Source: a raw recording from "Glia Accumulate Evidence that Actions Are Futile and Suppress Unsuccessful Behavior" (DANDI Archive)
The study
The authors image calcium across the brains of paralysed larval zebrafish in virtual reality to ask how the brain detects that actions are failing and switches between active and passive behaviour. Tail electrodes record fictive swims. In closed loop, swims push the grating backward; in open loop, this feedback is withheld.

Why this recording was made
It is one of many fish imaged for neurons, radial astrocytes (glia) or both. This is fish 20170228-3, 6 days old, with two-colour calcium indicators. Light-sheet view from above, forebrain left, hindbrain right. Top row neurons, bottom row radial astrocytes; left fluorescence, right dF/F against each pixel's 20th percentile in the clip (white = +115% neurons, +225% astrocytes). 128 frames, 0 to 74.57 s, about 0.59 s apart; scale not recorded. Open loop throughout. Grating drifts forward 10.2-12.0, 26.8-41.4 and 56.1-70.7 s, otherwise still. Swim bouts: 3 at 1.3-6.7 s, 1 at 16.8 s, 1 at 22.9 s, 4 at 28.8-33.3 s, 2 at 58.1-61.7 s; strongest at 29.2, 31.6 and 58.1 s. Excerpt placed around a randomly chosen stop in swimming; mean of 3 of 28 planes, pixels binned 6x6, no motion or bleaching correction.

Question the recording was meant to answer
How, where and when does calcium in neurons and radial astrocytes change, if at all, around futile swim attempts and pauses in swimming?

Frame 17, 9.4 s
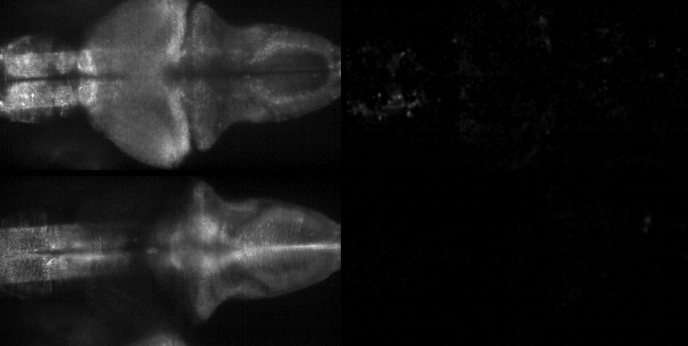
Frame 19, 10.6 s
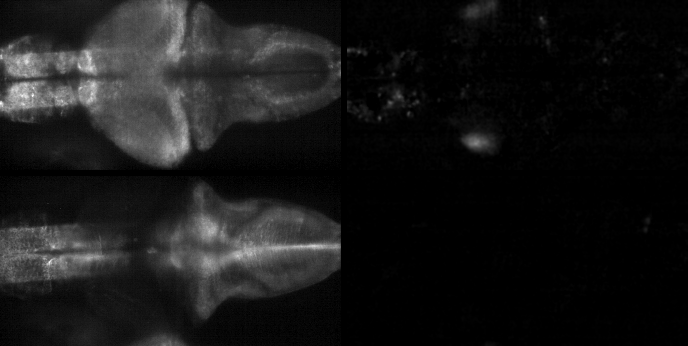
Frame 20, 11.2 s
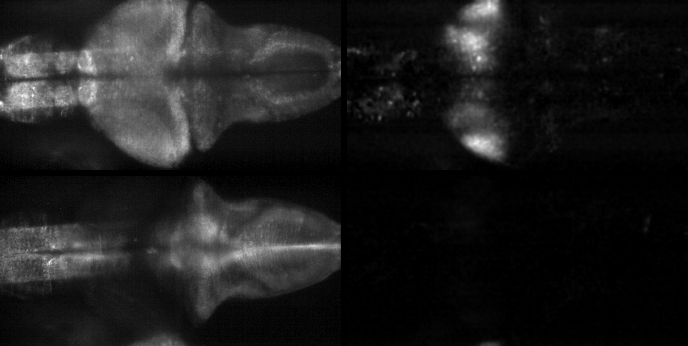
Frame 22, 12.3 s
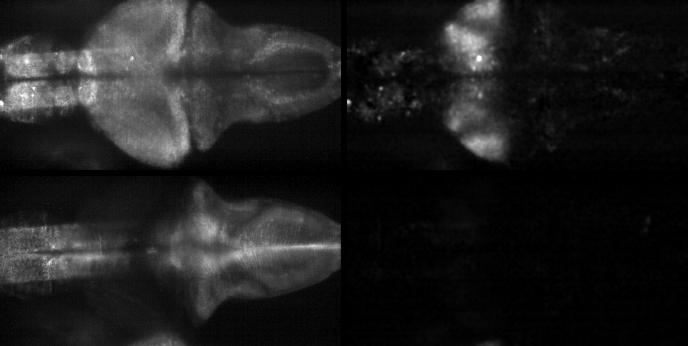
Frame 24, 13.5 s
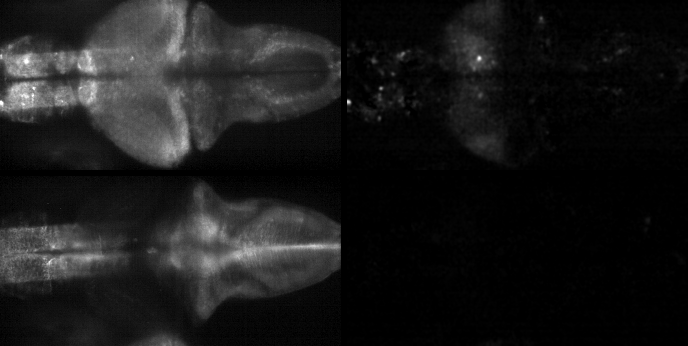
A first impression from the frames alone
Astrocytes active alone before the network event later appear as a dark hole in the glial response. Frames: a small two-spot glial focus is lit from about 4.7 s to about 17 s and nearly gone by 22.9 s. From about 44.6 s a compact dark spot sits at what looks like the same place inside otherwise raised glia. It is clear at 48.7-63.4 s, including the second rise, and faintly visible at 74.6 s. The later pre-bout focus on that side (27.6 s) lies slightly more caudal, so it probably belongs to different cells or processes. Inference: recently active astrocytes may be store-depleted, desensitised or faster to clear, which would give the glial network a cell-level memory of earlier activity. Alternatives: the early event raised those pixels' 20th-percentile baseline, or local tissue shifted slightly. The notes describe the focus but not the hole.

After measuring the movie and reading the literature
Dark hole in glial calcium is mostly baseline artefact
A small patch of hindbrain glia really does light up on its own before the big glial calcium wave, but the dark hole it seems to leave afterwards is mostly a display effect, because the patch's baseline was taken while it was still bright; only a small dip, within the ordinary spread of its surroundings, remains when the baseline is taken at a proper time.

Untested: single planes, the full recording, and any cellular mechanism. What follows concerns one glial focus in one clip.

Radial astrocytes of the larval zebrafish hindbrain can rise in calcium together after futile swimming. The first reader asked whether a patch active on its own beforehand is later left out of that rise.

The pixels are as described. A small glial focus lights up at about 4 s, and the later dark spot has its minimum on the same pixel. In the displayed dF/F, which uses each pixel's 20th percentile in the clip, it is at or below the 2nd percentile of hindbrain glial locations in 5 of 6 windows. Only the main of its two spots is dark.

The biology inferred from it is not supported. In raw fluorescence the patch rises from about 16.5 to 23.5 and is still about 18 at 27-29 s. With the network event filling the second half of the clip, the percentile baseline sits 14% above the patch's minimum, against 4% in its surround. Dividing by this inflated baseline makes a later normal level look like a deficit.

A baseline from frames 1-5, before the focus lit, removes the visible hole and puts the patch at the 24th to 66th percentile in 6 of 6 windows. Taking the baseline while two other foci were lit creates holes at 2 of 2 sites. Imposing the focus's early time course on 287 other locations lowers the display by 0.122 +/- 0.058, close to the observed -0.157. The reader's own check, a baseline at 18-25 s, deepens the hole because the patch was still bright.

Evidence against a pure artefact: a small negative residual persists, at the 13th to 26th percentile with three other fixed baselines and the 6th with a smoothed minimum. Decay is somewhat faster than in the ring (5.3 versus 6.5 s), though the 22nd percentile for this tissue. Focus B, normal in the first event, is low in the second (4.6th percentile).

Across foci there is no rule. With a smoothed-minimum baseline, below the 5th percentile later are 0 of 3 early foci in this movie, 0 of 9 in rec_15986381, 1 of 4 in rec_15986377 and 0 of 9 in rec_15986361, and early excess does not predict a deficit across locations in any of the four. This is weak evidence outside the main movie, because network events there are small or not identified.

The record mentions no hole; the 2019 paper could not be read. That calcium conclusions depend on baseline choice is already published (PMC8032960). What stands is an isolated glial calcium event and a caution about baselines; a slight memory effect cannot be excluded.

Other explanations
(a) Store depletion, desensitisation or cell memory, about 6% as a contributor. For: same pixel; the residual is negative under most baselines; raw half-decay 5.3 s in core versus 6.5 s in ring; the lowest core/ring log-ratio is -0.079 after versus -0.004 before the focus; focus B is low in the second event, -0.131, 4.6th percentile with the frames 1-5 baseline, 13th with smoothed minimum; focus C has half-decay 9.4 versus 8.1 s and is at the 10.7th percentile in frames 125-128. Against: relative gain 0.90 in event 1 (29th percentile) and 1.05 in event 2 (47th), event 2/event 1 at the 80th, decay at the 22nd, trough at the 31st; B and C, lit just before the wave, respond normally in the first event (56th and 55th); across locations, early excess does not predict a deficit (correlation 0.02 to 0.13).
(b) Ordinary spatial variation producing the residual, about 90% for the residual. For: most corrected values lie within the 13th-66th percentile. Against: same sign under most baselines, and 6th percentile with smoothed minimum.
(c) Tissue shift, about 1%. Against: at most 0.12 px, and the hole follows the choice of baseline.
(d) Video compression or saturation, about 1% for the hole. For: the focus has a square edge that looks like a codec block and may alter its outline. Against: grey values near it reach at most 194.
(e) A leaving or bleached object. Against: fluorescence stays at 17.2-17.9 at 55-58 s, not below the 16.3-16.7 start.

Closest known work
PMC8032960 (opened at passages) is nearest: the choice of F0 method strongly changes amplitude and duration of neuronal and astrocyte calcium events. Same: result depends on the baseline definition. Differs: rat accumbens slices and event statistics, no focus-then-hole image. Left as new: only this particular example, no new principle.
PMC12265949 (opened at passages): open-loop swimming raises hindbrain astroglial calcium, which returns over tens of seconds; microdomain events are mentioned. Nothing on suppression after a local event in the passages read.
PMC12889612 (opened at passages): futility and astrocyte state in zebrafish; nothing relevant in the passages read.
PMC8706707 (abstract only): spontaneous calcium activity in zebrafish cerebellar radial glia; no holes.
PMC8021869 (abstract only): norepinephrine calcium signalling and store-operated entry in olfactory bulb astrocytes; background only.

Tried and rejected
The first reader's proposed quiet baseline (18-25 s) deepens the hole (-0.226 in 85-92) because the focus was still raised then; that test would have wrongly favoured the biological reading. Motion, saturation and undershoot below the starting level were tested and rejected. My earlier statement that foci B and C respond fully is narrowed to the first network event: B is low in the second. My earlier statement that other movies had differences near zero is replaced by counts; one early focus in rec_15986381 at (261,280) had -0.07 under both baselines and is at the 17th-53rd percentile in a check. One focus in rec_15986377, (297,242), is at the 4th percentile under both baselines, not explained by the percentile baseline.
Could processing have produced it? Percentile dF/F over a 75 s excerpt: yes, it produced most of the hole. Averaging of 3 planes and 6x6 binning could blur or mix cells and could not be checked.

